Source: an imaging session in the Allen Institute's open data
# Three neurons take turns at the controls, and the one that fires with reaching for the spout wins

In one afternoon, three neurons in the same patch of a mouse's motor cortex were each wired, in turn, to a moving water spout. The first earned water on 9% of trials, the second on 16% and the third on 80%. The third succeeded on eight of its first ten trials and never got faster.

All three cells were watched throughout, so we can see what each did when it was not in charge. The first, cell A, fires during drinking, too late to earn the drink. Cell B is seldom active. Cell C fires when the mouse licks at a dry spout that has just come within reach. Once wired to that spout, C pulled it closer, which apparently invited more effort and so more activity in C. A response that already existed, together with a forgiving threshold, seems to have been enough to produce what looks like mastery of a brain–computer interface.

## The circuit and the task

Layer 2/3 of motor cortex combines sensory and movement signals and feeds the deeper layers that send commands to the body. Twenty hand-picked cells were imaged there, 125 µm below the surface, 19 times a second, in a head-fixed female mouse nearly four months old. She carried the red calcium indicator jRGECO1a, and the cells are presumably excitatory neurons that brighten when they fire. Activity is given here as percent brightening above the level seen while the spout was far away. The mouse had also been prepared for imaging noradrenaline axons, but these traces say nothing about them.

Each trial began with a sound and the spout withdrawn. Whenever the controlling cell was brighter than a set threshold, the spout advanced in steps of 0.68 mm, faster for brighter signals. Nine steps within ten seconds made water available at the next lick. Only licks that touched the spout were detected.

Other work shows that mice can learn this task within minutes. In a study of ten mice, success rose by 23% and the controlling cell's activity roughly doubled within 40 trials (Daie and colleagues, 2026 preprint, PMC12991118). The measurements below come from this one session, and the mechanisms attached to them are interpretations.

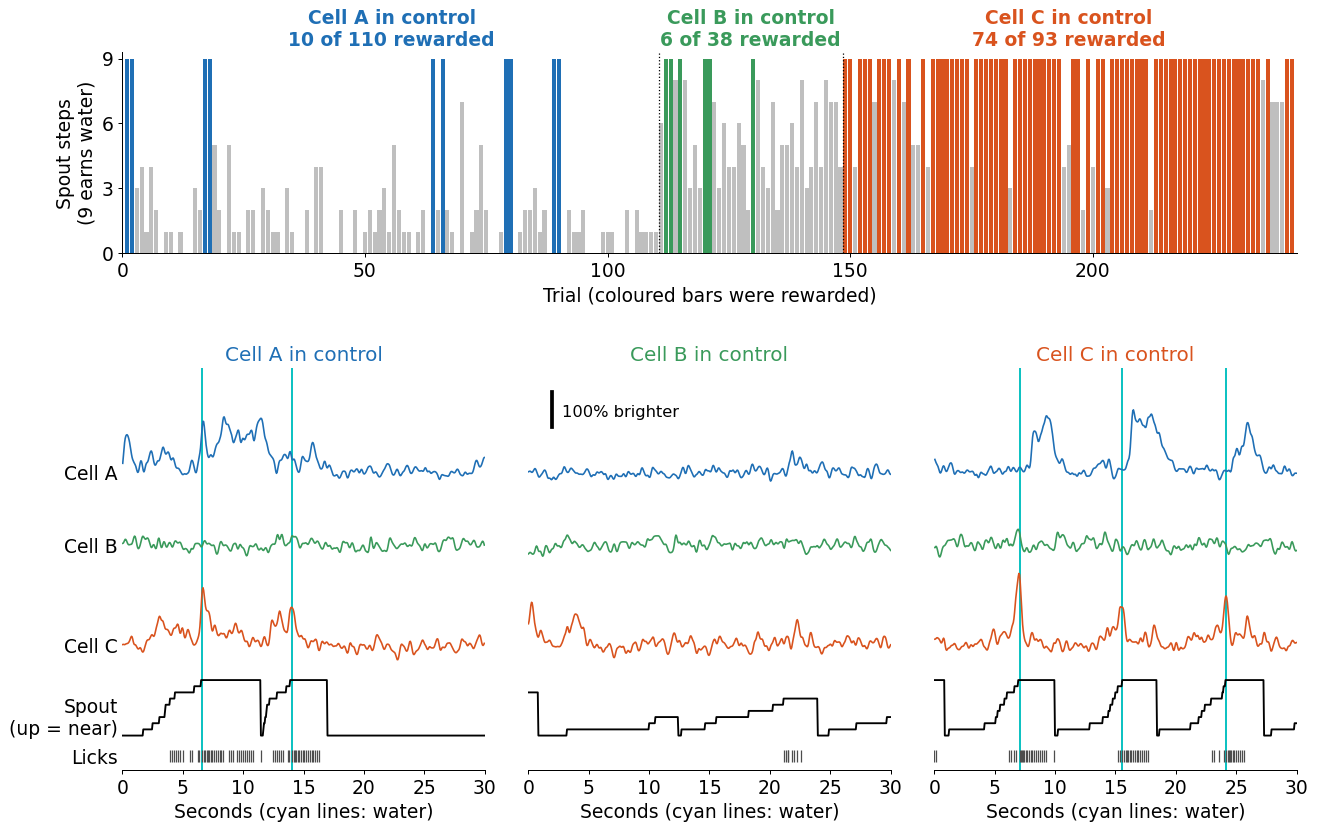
Cell A had control for 21 minutes and earned 10 rewards in 110 trials. Cell B had 7 minutes and earned 6 in 38. Cell C, which came last, had 16 minutes and earned 74 in 93. The terms were not equal. The thresholds lay 61%, 47% and 44% above the three cells' resting brightness, and single noisy images crossed them 1%, 6% and 9% of the time while the spout was far away. B and C therefore both received a steady trickle of nearly free steps, and A did not.

## Most cells fade when water arrives, and two switch on

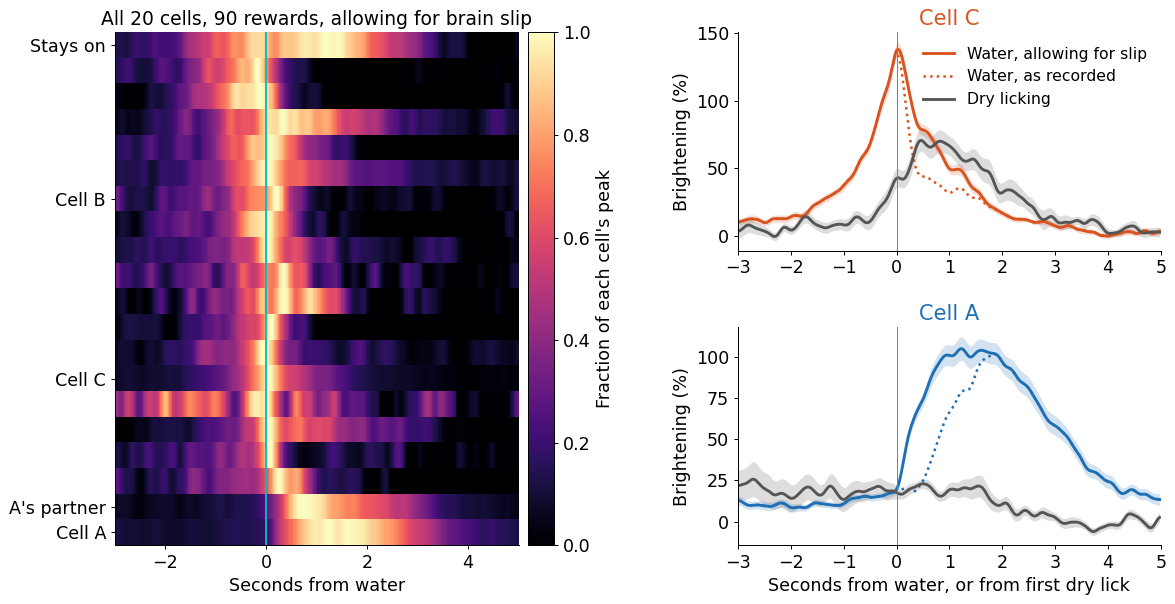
Averaged over all 90 rewards, 18 of the 20 cells brightened as the spout came in and were at or near their peak when the water arrived. They joined in a loose order, reaching half their peak between 1.6 and 0.25 s before water. Among the 13 strongest, that order repeated across alternate rewards (rank correlation 0.71). Cell C was one of the last to join, at 0.5 s before water, and by far the strongest, peaking at about 135%. C itself triggered most of these rewards, but it also reached about 110% at the 16 that other cells earned.

Just after the water, the brain slid by about 3.5 µm. The outlines through which the cells were measured took about a second to catch up, and meanwhile several cells looked dimmer than they were. C's signal leapt from 17% to 51% the instant its outline was recentred. Allowing for this slip, C and the average of the other 17 lost half their signal in roughly 0.7 s, about as long as they had taken to build up. One of the 17 stayed bright through most of the drink.

As the rest faded, the tongue was speeding up, from about four contacts a second to seven. These cells are therefore not counting licks. C averaged about 60% during licks at a dry spout and 15% during licks two to three seconds into a drink, when the outlines had caught up. The other 17 averaged 23% and 5%. Nor did they fade merely because the spout stopped moving. When it stalled short of water while the mouse licked, they held about 20% for the next second.

Two cells did the opposite. Cell A and a partner both reached half their peak within about half a second of water, as nearly as the slip lets one tell, and stayed bright for about three seconds. Even with the slip dimming them, they averaged 75% and 70% over the two seconds from 0.5 s after water, against only 14% and 10% in some 30 bouts of licking that brought no water. Dry bouts were shorter, but this does not explain the gap: A reached 16% in the most vigorous dry bouts, which averaged eight licks, and 61% in the least vigorous drinks, which averaged ten.

This patch of cortex thus distinguishes trying to get water from having it. A likely cause is a change of motor programme, from stretching for a distant spout to lapping and swallowing, with different inputs driving each. The two drinking cells could also be responding to water in the mouth or to reward itself. The recording cannot separate these.

## For cell A, one reward helps to earn the next

Cell A was capable of large responses, but it gave them at the wrong time. While it had control, 80% of its above-threshold signal came in the seven seconds after a reward, periods that made up only 5% of the block. Between rewards it seldom moved the spout far, and 33 trials passed without a single step.

This timing left a curious mark on behaviour: the rewards came in pairs. Eight of the ten fell on back-to-back trials, and the other two were separated by one miss. The mouse succeeded on 4 of 10 trials that followed a reward and on 5 of 99 that followed a miss (p = 0.004). In each of those four repeat successes, the spout took four to seven steps in about the first second of the trial. After a miss it averaged 0.2 steps in that time.

The probable explanation is spillover. The rig waited for a brief lull in the cell before starting a new trial, but A's drinking response outlasted the lull and paid for much of the next approach. The chain never reached a third reward, and success did not grow over the block. A's response to water was about as large when it controlled nothing (70% in C's block) as when it was in charge (87%).

Cell B failed for a simpler reason. Averaged over half a second to quieten the noise, it was more than 50% above rest for only about 0.5% of the time, compared with 4–12% for A and C. Under its control the distant spout advanced at 0.55 steps a second, close to the 0.51 expected from imaging noise alone. Only one of its last 25 trials was rewarded.

## The spout drives the cortex

The two failed blocks provide a useful experiment. The spout moved at irregular moments, often because of noise, and cell C had no say in it.

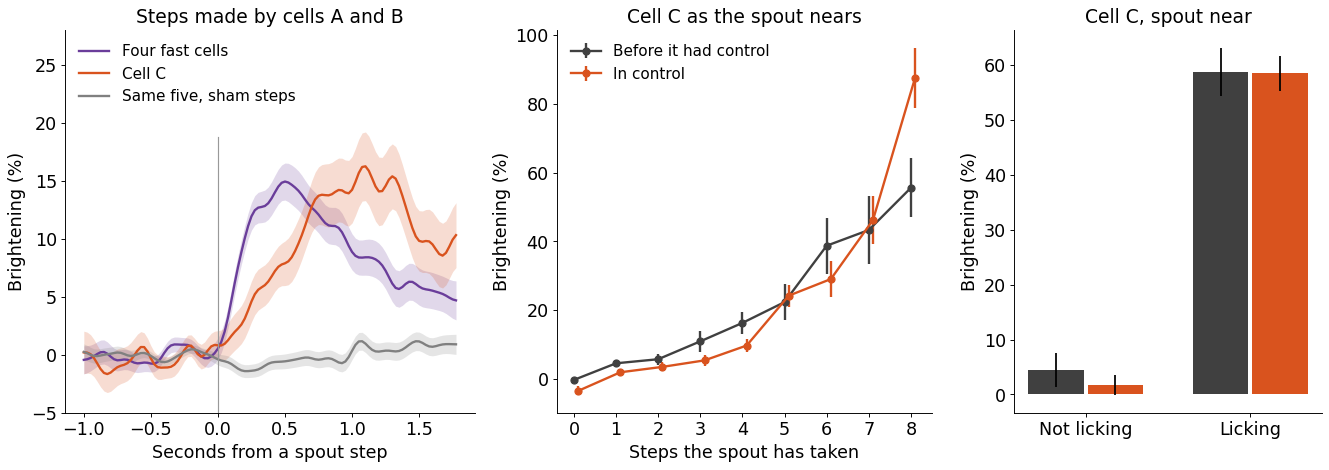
After 190 such steps, each preceded by a second without steps or licks, 12 to 15 of the 20 cells brightened reliably, depending on the time window. The average response was small, about 6%, and the largest was 18%. Ten cells responded even to lone steps that drew no detected lick. Sham steps, meaning threshold crossings in a cell that was not connected to the spout, were followed by no rise. So the movement of the spout itself appears to be the cause.

The responses came in sequence. Four fast cells reached half their peak 0.12–0.22 s after the step. Cell C followed at about 0.55 s, with a wide uncertainty of 0.25–0.67 s. When the mouse answered with a lick, as she did after about one step in eight, the tongue touched at a median of 0.65 s.

The fast cells probably reflect the sensation of the step or a quick orienting movement. In the published version of the task, a pole on the spout signals its position to the whiskers, and the motor may also be heard. C's delay places it nearer to the mouse's reply than to the stimulus.

## Cell C fires with the attempt to drink

Before it ever had control, C grew brighter as the spout approached, from no change at the starting position to 22% after five steps and 56% after eight. It was brighter with the spout near than far in 29 of the 34 trials that allowed the comparison, and its difference was the largest of all 20 cells. Elapsed time was not the cause, because C stayed within a few percent of rest even late in trials as long as the spout remained far away.

Nearness alone was not the cause either. The tongue typically first touched the spout after five steps. With the spout at least that close, C averaged 59% while the mouse was licking and only 4% when she was not. When C was later given control, the figures were almost identical: 58% and 2%. It began to rise about half a second before the first contact.

C therefore seems to belong to the act of reaching for the spout. That could mean the tongue, the jaw, or a forelimb or postural effort that accompanies them, since the body was not filmed. Signals of this kind are expected. Movement-related activity is found across the mouse brain and is strongest in motor regions (PMC12779545).

## Wiring cell C to the spout probably closes a positive feedback loop

With C in control, a rewarded trial had two stages. The first five steps took a median of 5.0 s, a creep little faster than imaging noise would produce. Then the mouse began to lick, and the last four steps took 1.1 s. The spout accelerated from 0.7 steps a second when far to 2.8 when near. Under cell B, with a similar threshold, it went only from 0.55 to 0.8.

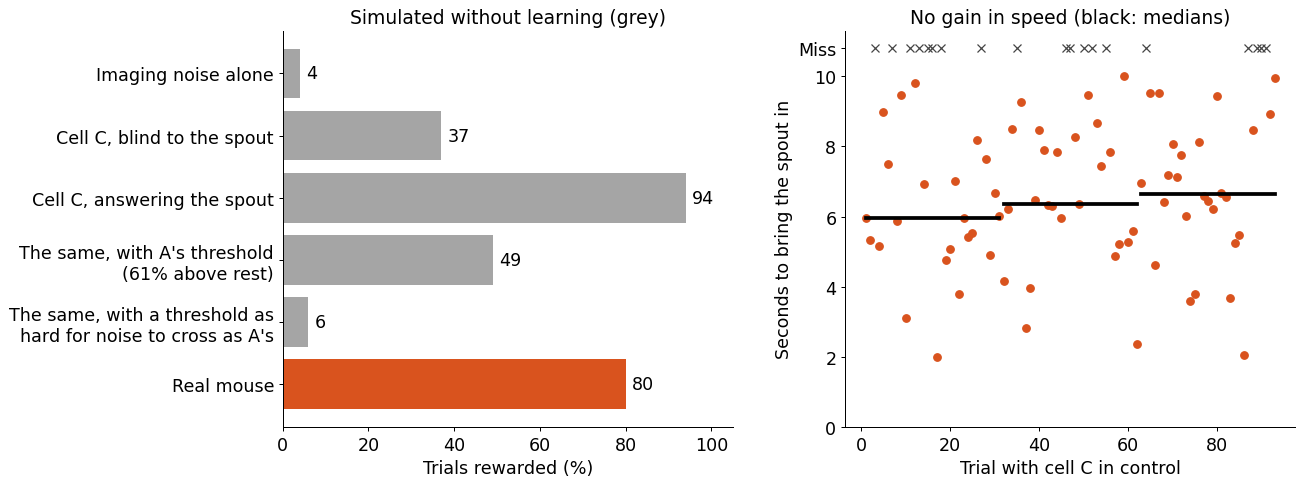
A simulation tests whether this needs any learning. It uses a copy of the rig's rule, which reproduces the real outcome on 92–99% of trials, and feeds it only activity that C produced before it had control. Imaging noise alone wins 4% of trials. C's activity from times when the spout was far away wins 37%. When C is allowed to respond to the spout's position as it did in the earlier blocks, it wins 94%, in a median of 6.6 s. The real mouse won 80%, in 6.5 s.

These figures are approximate. Noise alone could win up to 20% at the slightly higher noise level of C's own block. Depending on how the borrowed activity is pieced together, success ranges from about 15–65% without the response to the spout to 85–100% with it. In every version, the response C already had is enough.

The threshold matters too. At A's threshold of 61% above rest, the simulated C wins about half its trials. But C's signal is noisier than A's, and a threshold as hard for noise to cross would lie about 80% above rest. There C wins only about 6%, because the spout rarely gets close enough to start the loop. Given terms as lenient as C's, A would win anywhere from 20% to 90% and B roughly 25–55%, depending on how the terms are matched. The contrast between the three blocks is therefore partly the experimenter's doing.

The likely mechanism has two parts. Noise and background firing carry the spout into reach. Then a loop running through the body takes over: spout, sensation, licking effort, cell C, spout. Water ends the effort, and C fades.

## The circuit changed little while it succeeded

Across the three thirds of C's block, the mouse won 23, 25 and 26 of 31 trials, with no reliable trend. The median time to bring the spout in was 5.9, 6.4 and 6.6 s. C's activity in the last second before water was 84%, 72% and 70%. Its activity early in the trial, where an increase would have saved the most time, stayed at 4–6%.

The neighbours kept their roles too. The cells that most preferred a near spout in the first two blocks also preferred it most in the third (correlation 0.93 across cells). A readout built from the first two blocks could tell, from half a second of activity in the third, whether the spout was far, the spout was near or the mouse was drinking. With chance at 33%, one random cell scored 46%, five scored 61%, ten scored 69% and all twenty scored 74%. Cells A and C together scored 70%, and the other eighteen did about as well without them. One strong cell of each kind is nearly enough, and their neighbours largely repeat the message.

Some evidence leans towards learning. Success rose from 13 of the first 20 trials to 18 of the next 20 before misses returned, a gain as large as the published one but within chance (p = 0.13). C's burst around the moment of water was also larger when it had control, 118% against 95%, although a rule that triggers water when C is bright would produce that by itself. Licks per reward fell by nearly a third over the block, so fading thirst may have hidden a gain. Modest learning remains possible, and the mouse may have acquired her response to the spout on earlier days. The doubling of activity reported in other mice did not occur here.

## How much of this is really single cells?

Two contaminants matter. The first is the glow of surrounding axons and dendrites, which enters every cell's signal. With the activity shared across the field removed, C kept about two thirds of its preference for a near spout in the first two blocks, but only one other cell kept a reliable preference. The counts of 18 approach cells and up to 15 step-responsive cells are therefore upper limits, and the weaker members may be reporting their surroundings. No two traces appeared to be the same cell. Even the two drinking cells had nearly independent noise.

The second is motion. The brain shifted by 2–3 µm as the spout came in, before sliding back after the water, and C's brightness correlated with displacement at about 0.4. Allowing for displacement removed 40–70% of C's near-versus-far difference, depending on the method. Some of that may be artefact, and some is expected of any true movement neuron, because the same effort shifts the brain. With the brain within 1 µm of rest, C was still brighter with the spout near than far: about 10% against 1% before it had control, and 21% against 2% afterwards. Running was not a factor, as the mouse sat in a tube, but arousal was not measured.

The wider lesson is offered as a guess. An interface whose output the animal can sense and react to becomes part of the circuit. A neuron that fires in reaction to progress will amplify that progress, and a neuron that fires after success will be of little use however strongly it fires. Moving the spout independently of the controlling cell, or hiding its approach from the mouse, would show how much of a good performance rests on such a loop.

